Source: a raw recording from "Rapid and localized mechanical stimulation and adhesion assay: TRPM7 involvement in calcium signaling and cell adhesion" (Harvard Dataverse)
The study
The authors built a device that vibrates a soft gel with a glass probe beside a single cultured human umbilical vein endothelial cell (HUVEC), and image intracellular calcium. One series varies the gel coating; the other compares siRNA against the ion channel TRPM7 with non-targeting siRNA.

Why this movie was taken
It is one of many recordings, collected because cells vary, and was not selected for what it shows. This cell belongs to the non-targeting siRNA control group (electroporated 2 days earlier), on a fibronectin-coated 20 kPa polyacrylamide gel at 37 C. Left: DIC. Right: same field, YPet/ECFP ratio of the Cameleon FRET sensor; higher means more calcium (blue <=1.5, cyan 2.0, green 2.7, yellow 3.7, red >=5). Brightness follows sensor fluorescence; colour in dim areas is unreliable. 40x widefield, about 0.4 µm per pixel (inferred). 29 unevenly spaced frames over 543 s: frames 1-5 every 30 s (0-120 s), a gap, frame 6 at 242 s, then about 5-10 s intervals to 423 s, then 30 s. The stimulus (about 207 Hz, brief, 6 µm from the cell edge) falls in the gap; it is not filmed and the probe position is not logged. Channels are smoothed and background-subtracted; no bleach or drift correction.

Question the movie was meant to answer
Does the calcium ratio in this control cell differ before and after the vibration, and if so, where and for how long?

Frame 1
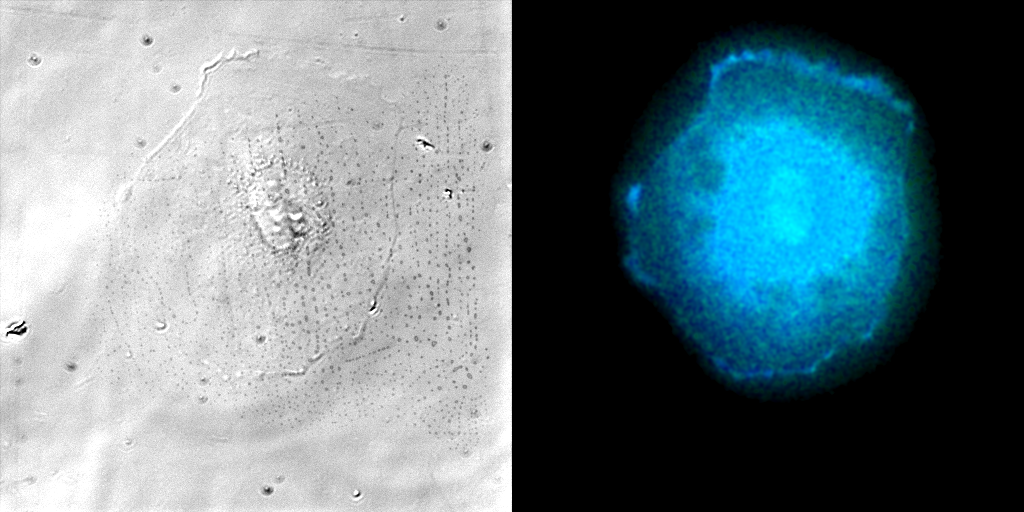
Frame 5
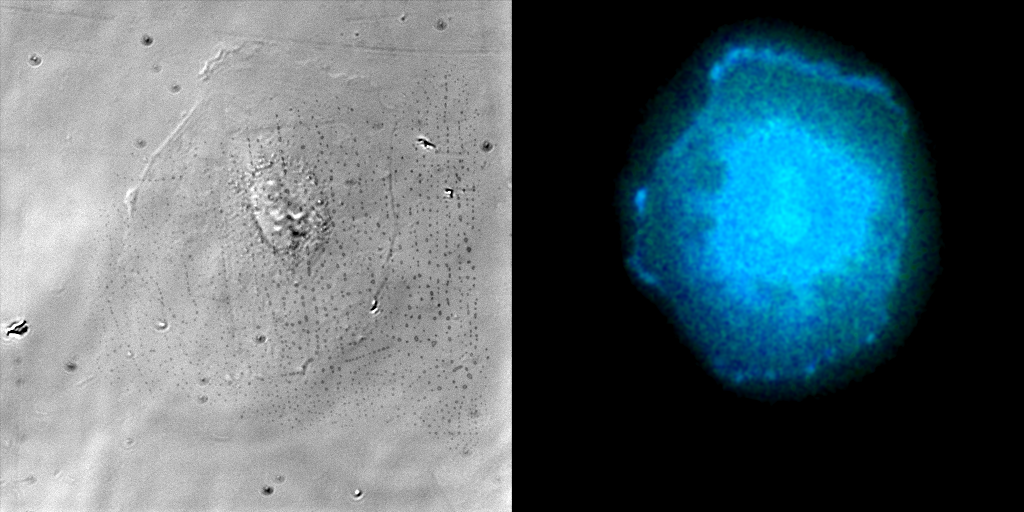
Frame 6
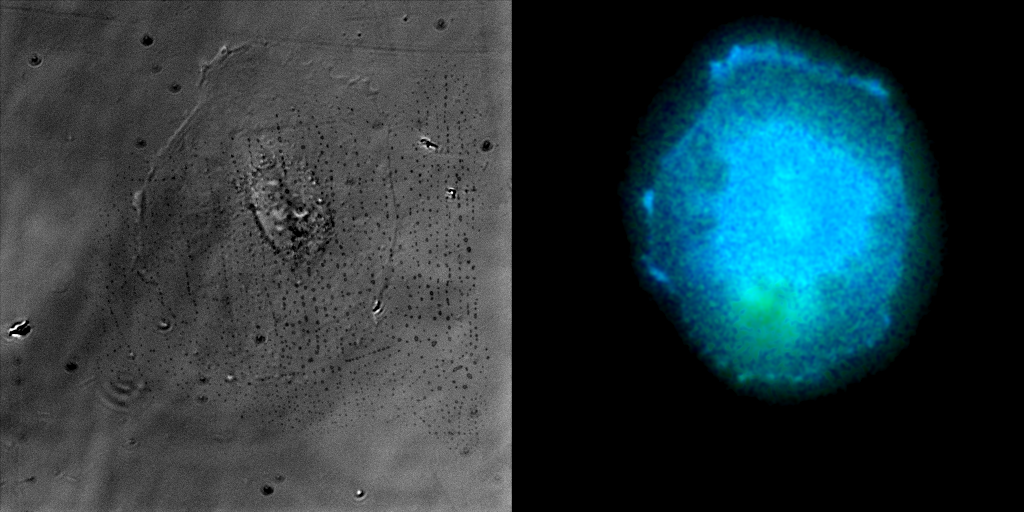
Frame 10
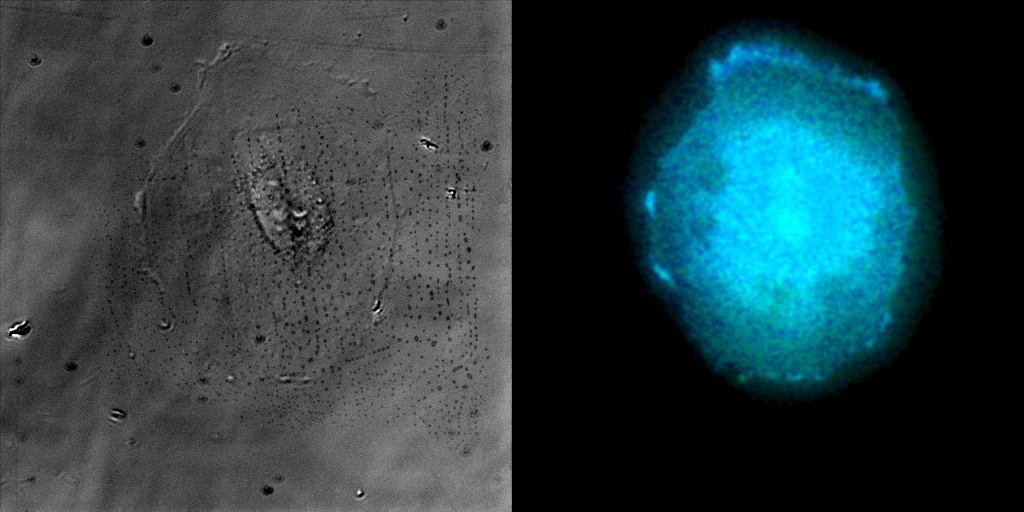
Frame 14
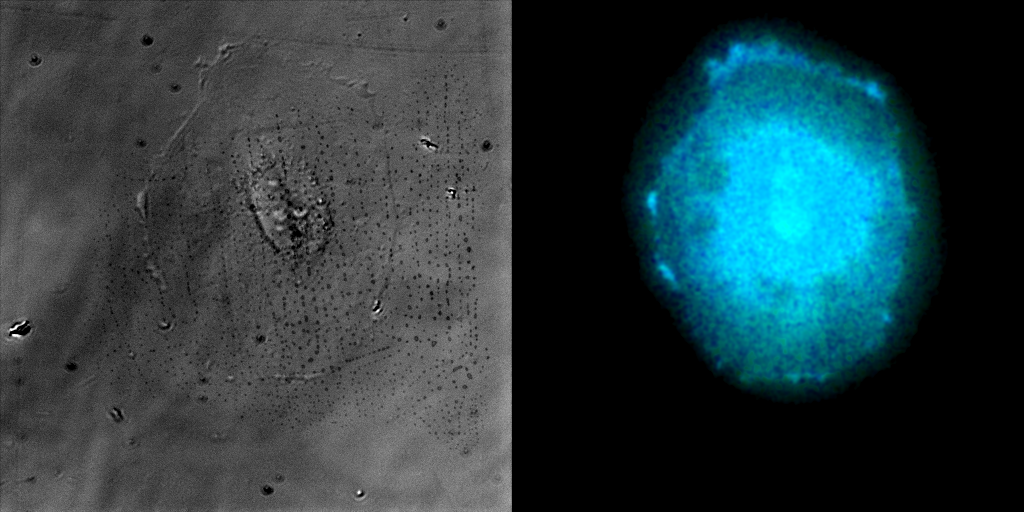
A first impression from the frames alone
The calcium patch collapses by spreading, not clearance, and recruits no regenerative wave. Seen: the Cameleon ratio grows from frame 6 to 7-8, reaching about 2.15-2.25. It then flattens by frame 10, while the rest of the cell becomes slightly and almost evenly raised. By the notes' measurements the patch lost more than half its height while the cell average hardly fell, and distant regions peaked later and lower. Established: diffusion through buffers gives delayed, attenuated spread, whereas regenerative IP3-receptor release tends to keep its height. Inference: this cell took a subthreshold calcium dose, so redistribution and the slower removal by pumps can be read separately. Another control in the series rose across the whole cell, so a threshold between local and global responses is a plausible explanation.

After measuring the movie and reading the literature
Calcium patch spreads and fades; one dose insufficient
After a nearby vibration, one spot in a single endothelial cell filled with calcium that spread outward and weakened with distance, but a single finished dose moving by diffusion at one speed does not reproduce both the lingering spot and the early small rise at the far side.

What could not be tested comes first. No drug, calcium-free or dye arm exists for this cell, so entry, store release and membrane leak cannot be told apart. The sensor's response time is unknown, and that weakens one obvious argument below.

The description is confirmed for one event in one cell. At 242 s a patch lies between nucleus and lower margin. It reaches about +0.30 (ratio near 2.15) at 247 s and falls to +0.13 by 273 s, while the cell mean falls only from its 253 s maximum of +0.066 to +0.055. Regions beyond 60 µm rise later and lower, to about +0.035, equally in bright and dim pixels. Smoothing, colour encoding and depth averaging could bias the numbers but would not create the patch.

The interpretation is partly supported. Clearance alone would halve the mean by 273 s, which it did not, so spreading dominates the first collapse. Height drops about 7-fold with distance, which argues against a full-height wave.

But a single finished dose spreading at one rate fails. Starting from frame 8, a diffusion coefficient of 20 µm²/s fits the core at 273 s yet predicts 0.011-0.015 at the far end, where 0.036 is seen; 80-200 fits the far end but flattens the core. The gradient also stops relaxing after 273 s. A source that lingers near the margin explains this, and the fits place it there, close to a small body in DIC.

Two stronger claims did not survive. The cell mean rises 2.5-fold between 242 and 253 s, but a 5-8 s sensor lag could account for most of that. The far rise might suggest a weak cell-wide input, and adding one improves the fit; yet with the near region clamped to the data, a faster coefficient explains most of it: about 70 here and 45 in TRPM7-D1-C6. The 9-28 µm²/s between frames is probably biased low by the lingering source. Redistribution and pumping therefore cannot be read separately.

Among five other movies, one clearly shows local spreading (a TRPM7 siRNA cell, with net growth surviving lag correction), one is suggestive and three do not. No other control gives a clear, stimulus-locked repeat, and a threshold is not testable.

The source paper already reports local responses weaker with distance, and the laboratory's 2011 paper links global ones to entry, PLC and stores. What is left is a kinetic detail. Calcium removal at chosen delays, store depletion, a permeability dye and one-second imaging would decide.

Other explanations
Percentages overlap where stated.
1. One finished dose, then redistribution with slow removal (first reader): about 10%. Against it: no single D fits core and far cell, and the gradient persists. For it: sensor lag can explain most of the early growth in total.
2. Regenerative full-height wave: about 5%. Height falls about 7-fold; spread slows with distance.
3. Two forms of the best explanation that these data do not separate: (a) one faster D of 45-70 with a lingering local source; (b) D about 20 plus a weak cell-wide input. Form (b) fits better (rms 0.0165 to 0.0154; same direction under four sensor transforms), but it has extra parameters and its removal rate reaches the grid edge. Form (a) is compatible with 38±11 µm²/s quoted for calcium at D=45, less so at 70.
4. Spread limited by IP3 or by calcium-bound sensor: about 15%. Effective IP3 values from below 10 to about 100 are quoted, so D does not name the messenger.
5. Small membrane leak as the lingering source: about 20%, overlapping with the best explanation. DIC body near the ratio spot; no permeability dye.
6. Display, focus, averaging or background artefact for the patch: under 3%.

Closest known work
Nearest: PMC3203865 (opened). Same laboratory, HUVECs, Cameleon and a vibrating probe. Global (80%) and local (20%) responses; thapsigargin or U73122 gives mainly local ones; EGTA abolishes most. Same: local versus global, and entry followed by IP3/ER release. Left as new: only the kinetic test showing that a single dose with one D does not fit one local response.
PMC4422584 (opened): local response weaker with distance; peak only.
PMC4337650 (opened at passages): laser-tweezer force in human mesenchymal stem cells; ER release; no change in an IP3 reporter. Different cell and stimulus.
PMC9941478 (opened at passages): theory; quotes calcium D 38±11 and IP3 D 283±53 µm²/s in oocyte extract. Supplies comparison values.
PMC1885971 (abstract only): slow, decrementing calcium spread in snail neurones. Similar physics, different cell.
PMC3531288 (abstract only): waves along chains of endothelial cells, between cells rather than within one.

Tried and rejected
- Clearance only: rejected.
- One finished dose plus one D: rejected for core and far cell together.
- Growing mean as proof of continuing input in this cell: withdrawn, because a 5-8 s sensor lag could produce most of it.
- Far rise as proof of a second, cell-wide source: withdrawn. With the near region clamped, D about 70 brings the far prediction at 273 s to 0.029 against 0.035 observed, and D=110 to 0.038; in TRPM7-D1-C6 D about 45 gives 0.225 against 0.242.
- Static sensor nonlinearity (linear, square root, square, fourth power): does not remove the far undershoot of local-only fits.
- Thickness weighting by fluorescence: same result, but fluorescence is clipped in the cell centre.
- Threshold between local and global as two groups of peak height: not testable with six movies.
- A check returned no output and was replaced by a check. A check printed only part of the TRPM7-D1-C6 clamp table; a check reran it.

